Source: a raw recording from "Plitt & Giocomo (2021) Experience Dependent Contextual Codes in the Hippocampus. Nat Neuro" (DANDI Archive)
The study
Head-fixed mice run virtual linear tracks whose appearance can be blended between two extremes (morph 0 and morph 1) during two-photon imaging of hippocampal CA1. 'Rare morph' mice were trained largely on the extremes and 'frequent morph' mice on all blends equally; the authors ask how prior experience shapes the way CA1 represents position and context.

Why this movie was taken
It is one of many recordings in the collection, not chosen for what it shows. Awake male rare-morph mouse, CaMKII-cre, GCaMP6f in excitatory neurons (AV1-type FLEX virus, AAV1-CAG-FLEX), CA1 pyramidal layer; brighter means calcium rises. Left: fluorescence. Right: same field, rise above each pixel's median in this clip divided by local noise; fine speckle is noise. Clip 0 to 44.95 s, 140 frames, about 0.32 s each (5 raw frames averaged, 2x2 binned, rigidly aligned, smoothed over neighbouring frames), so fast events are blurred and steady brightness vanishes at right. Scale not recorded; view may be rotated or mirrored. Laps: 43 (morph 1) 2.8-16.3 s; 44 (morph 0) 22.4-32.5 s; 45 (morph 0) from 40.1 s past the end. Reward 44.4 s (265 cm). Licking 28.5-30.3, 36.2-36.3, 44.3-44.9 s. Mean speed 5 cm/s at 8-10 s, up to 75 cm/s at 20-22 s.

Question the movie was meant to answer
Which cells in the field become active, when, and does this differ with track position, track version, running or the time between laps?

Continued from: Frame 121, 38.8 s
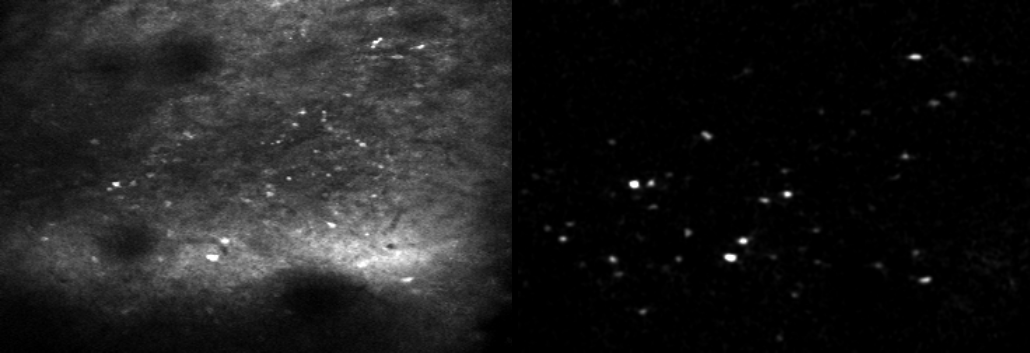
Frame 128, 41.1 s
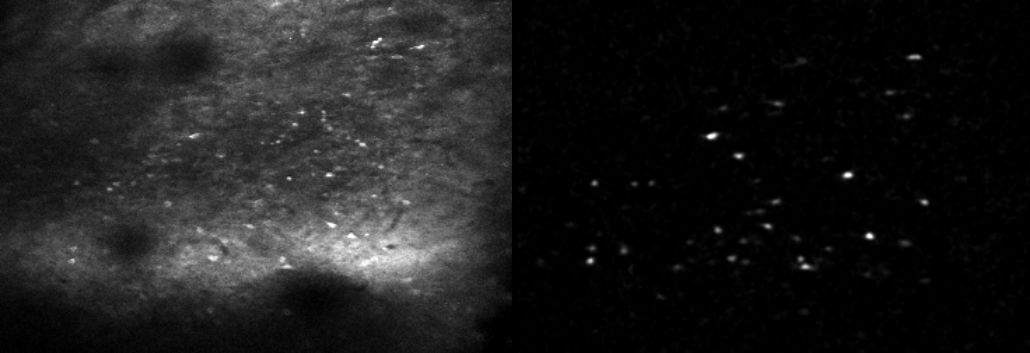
CA1 drops part of its between-lap ensemble and recruits a new one as the second morph 0 lap starts (40.1 s). The very strong neuron along the bright band falls to less than half over about 1 s, with a smaller second rise at 40.4 s. The population thins only briefly at lap onset and has recovered within about 0.6 s, a much weaker lull than at the morph 1 start, and mean speed hardly changes (68, then 71 cm/s). A general pause at lap starts is therefore not well supported.

Two side-by-side neurons bridge the transition: the second catches up by 39.1 s, both stay strong until 40.4 s, then dim together to a trace by 41.1 s, as GCaMP6f would if firing stopped. An elongated body at the tissue edge, almost silent at 39.5 s, is rising by 39.8 s and strong by 40.1 s. The track's appearance cannot have started any of these.

Several scattered neurons then rise between 40.4 and 41.1 s, reached at about 74 cm. At least two of them also fired at 23.3-23.9 s, at roughly 70 to 120 cm on the earlier morph 0 lap, and neither was active there on the morph 1 lap. That return at a similar position is what place cells tuned to the morph 0 track would do, although time since lap start is much the same on both laps.

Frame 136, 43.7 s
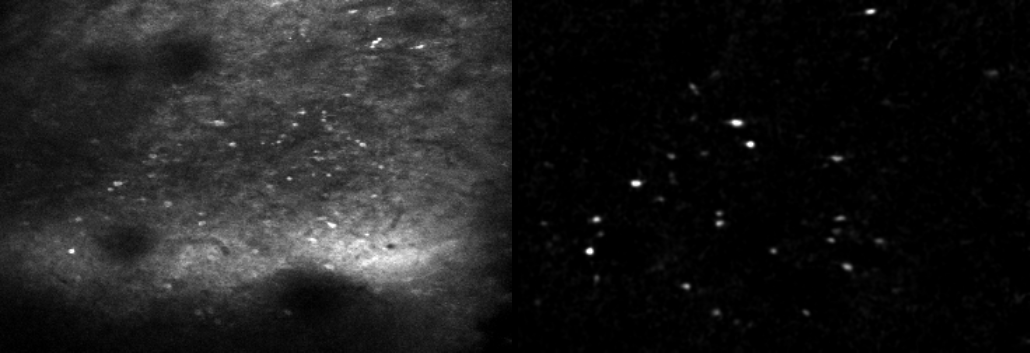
CA1 hands activity through three successive ensembles in under 3 s, as the mouse runs from about 74 to 240 cm toward the reward at 265 cm, reached at 44.4 s. An average near 60 cm/s, with brief visits to each place field, would explain the rapid turnover.

The cells strong at 41.1 s weaken together by 41.4 s and are mostly silent by 42.0 s, just after a neuron with a trailing process, probably a dendrite, peaks. Two others take over at 42.4-42.7 s and fade after 43.0 s. A close pair beside one of them then becomes very strong, one member leading slightly at 43.0 s.

Five cells active in this stretch also fired on the earlier morph 0 lap within about 50 cm of the same position, and none was active there on the morph 1 lap. Repetition at matched positions supports place firing specific to the morph 0 track, although speed and time since lap start were similar on the two morph 0 laps.

Several distant cells also strengthen by 43.3 s. All precede licking (44.3 s) and reward, so neither can have triggered them; late-track position or approach to reward could. At an end of the bright band, one neuron active until 42.7 s is replaced by 43.3 s by a close neighbour, so what looks like one lasting cell is another handover.

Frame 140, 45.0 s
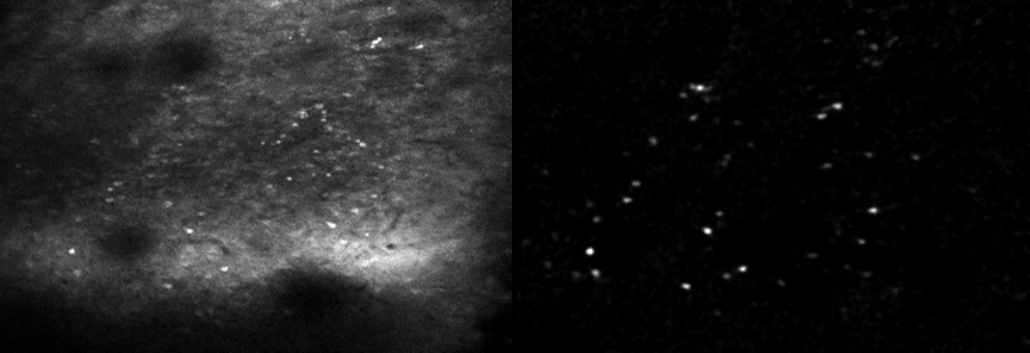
CA1 swaps its late-approach ensemble for another as the mouse slows near 260 cm, starts licking (44.3 s) and gets its reward (44.4 s). The very strong pair declines unevenly and is close to baseline by 44.6 s. In a stacked pair, one cell overtakes its partner at 44.0 s and outlasts it.

A neuron with a trailing process, probably a dendrite, goes from a trace at 44.0 s to strong at 44.3 s, and its neighbour follows at 44.6 s. Its early rise suits position, reward approach or lick onset better than reward delivery; in other CA1 work a subset of cells fires relative to reward rather than to place [PMC12229899]. Three others jump from traces at 44.3 s to strong at 44.6 s; reward or licking might contribute, but temporal smoothing blurs their onsets. Smoothing may also explain the near standstill to 45.0 s.

The neuron at the band's end stays bright from 43.3 s, so reward neither starts nor stops it. Across the clip, ensembles turn over on and off the track. The two morph 0 laps reuse some cells at matching positions while the morph 1 lap does not, which points to place firing that depends on the track, but three laps cannot establish it for any one cell.

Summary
CA1 pyramidal neurons fire sparsely: excitatory inputs recruit a few cells while inhibition restrains the rest. Here GCaMP6f shows small ensembles replacing one another, mostly within 1-2 s, on and off the track. On the morph 1 lap (2.8-16.3 s), staggered transients thin to a few cells near 8.4-8.7 s, when the mouse slows near 275 cm, then broaden from 10.3 s to a peak near 12.6-12.9 s. Between laps the mouse keeps running and turnover continues. On the first morph 0 lap (22.4-32.5 s), adjacent cells and probable dendrites along the bright band are active in turn around 24.3-28.1 s, and the ensemble changes near licking. Another between-lap set builds by 35.2 s, including a neuron with a radiating arbor. On the second morph 0 lap, ensembles turn over quickly from 41.1 s to reward (44.4 s), and some cells of the first morph 0 lap return. A few neurons outlast these changes, probably through repeated firing.

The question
Partly. Position and version: 8 or 9 cells fire strongly on both morph 0 laps, all within about 60 cm of the same position, against about 2 expected by chance. Between the morph 1 lap and either morph 0 lap at most two match, no more than chance. This is what place cells that remap between tracks would do; in CA1 of mice moved between two virtual environments, field locations were essentially uncorrelated [PMC13092332]. Time since lap start nearly coincides with position on the two morph 0 laps, and only one morph 1 lap was filmed; another clip of this mouse shows such repetition clearly for only one of three pairs of morph 0 laps, so a missing match is weak evidence. Running: the number of active cells does not follow mean speed over the clip, although it is low at 5 cm/s (8-10 s). Between laps: about as many cells are active as on the track, mostly different ones; of some 295 bright spots, about 170 are active only on the track, 77 only between laps and 49 in both.

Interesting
1. Cells return on the second morph 0 lap (for example at 23.3 and 41.1 s, both near 70 cm, and at 26.2 and 44.0 s, both near 250 cm). They may be place cells specific to that track. I am fairly sure of the repetition, less sure that track version explains it. Test: many interleaved laps at varied speeds, to separate position from time.

2. Close neighbours sometimes fire in turn (11.6-12.3, 17.5-18.4, 24.3-25.9, 28.5-29.8, 42.4-43.3 s). Such successions are about as common as when cell positions are shuffled, so independently tuned cells lying together explain them; other work also finds no relation between firing position and anatomical proximity in CA1 [PMC12933062]. Competition through local inhibition is not needed. Test: the same comparison over a whole session.

3. Two different neurons near the tissue edge light up with their dendrites: one at 0.0 s, another at 33.6-36 s whose fine branches fade before the soma. The second's branches also appear at 3.9 s, on the morph 1 track, so it is not a between-lap cell. Bursts may load the dendrites, with thin branches clearing calcium faster. Test: faster multi-plane imaging.

4. Activity is lowest at the morph 1 lap start (about 3 s), but the dip is weaker at 22-23 s and brief at 40 s, mean speed barely changes at any of them, and other clips show no consistent dip, so a general reset at lap starts is doubtful. Test: average many lap starts.

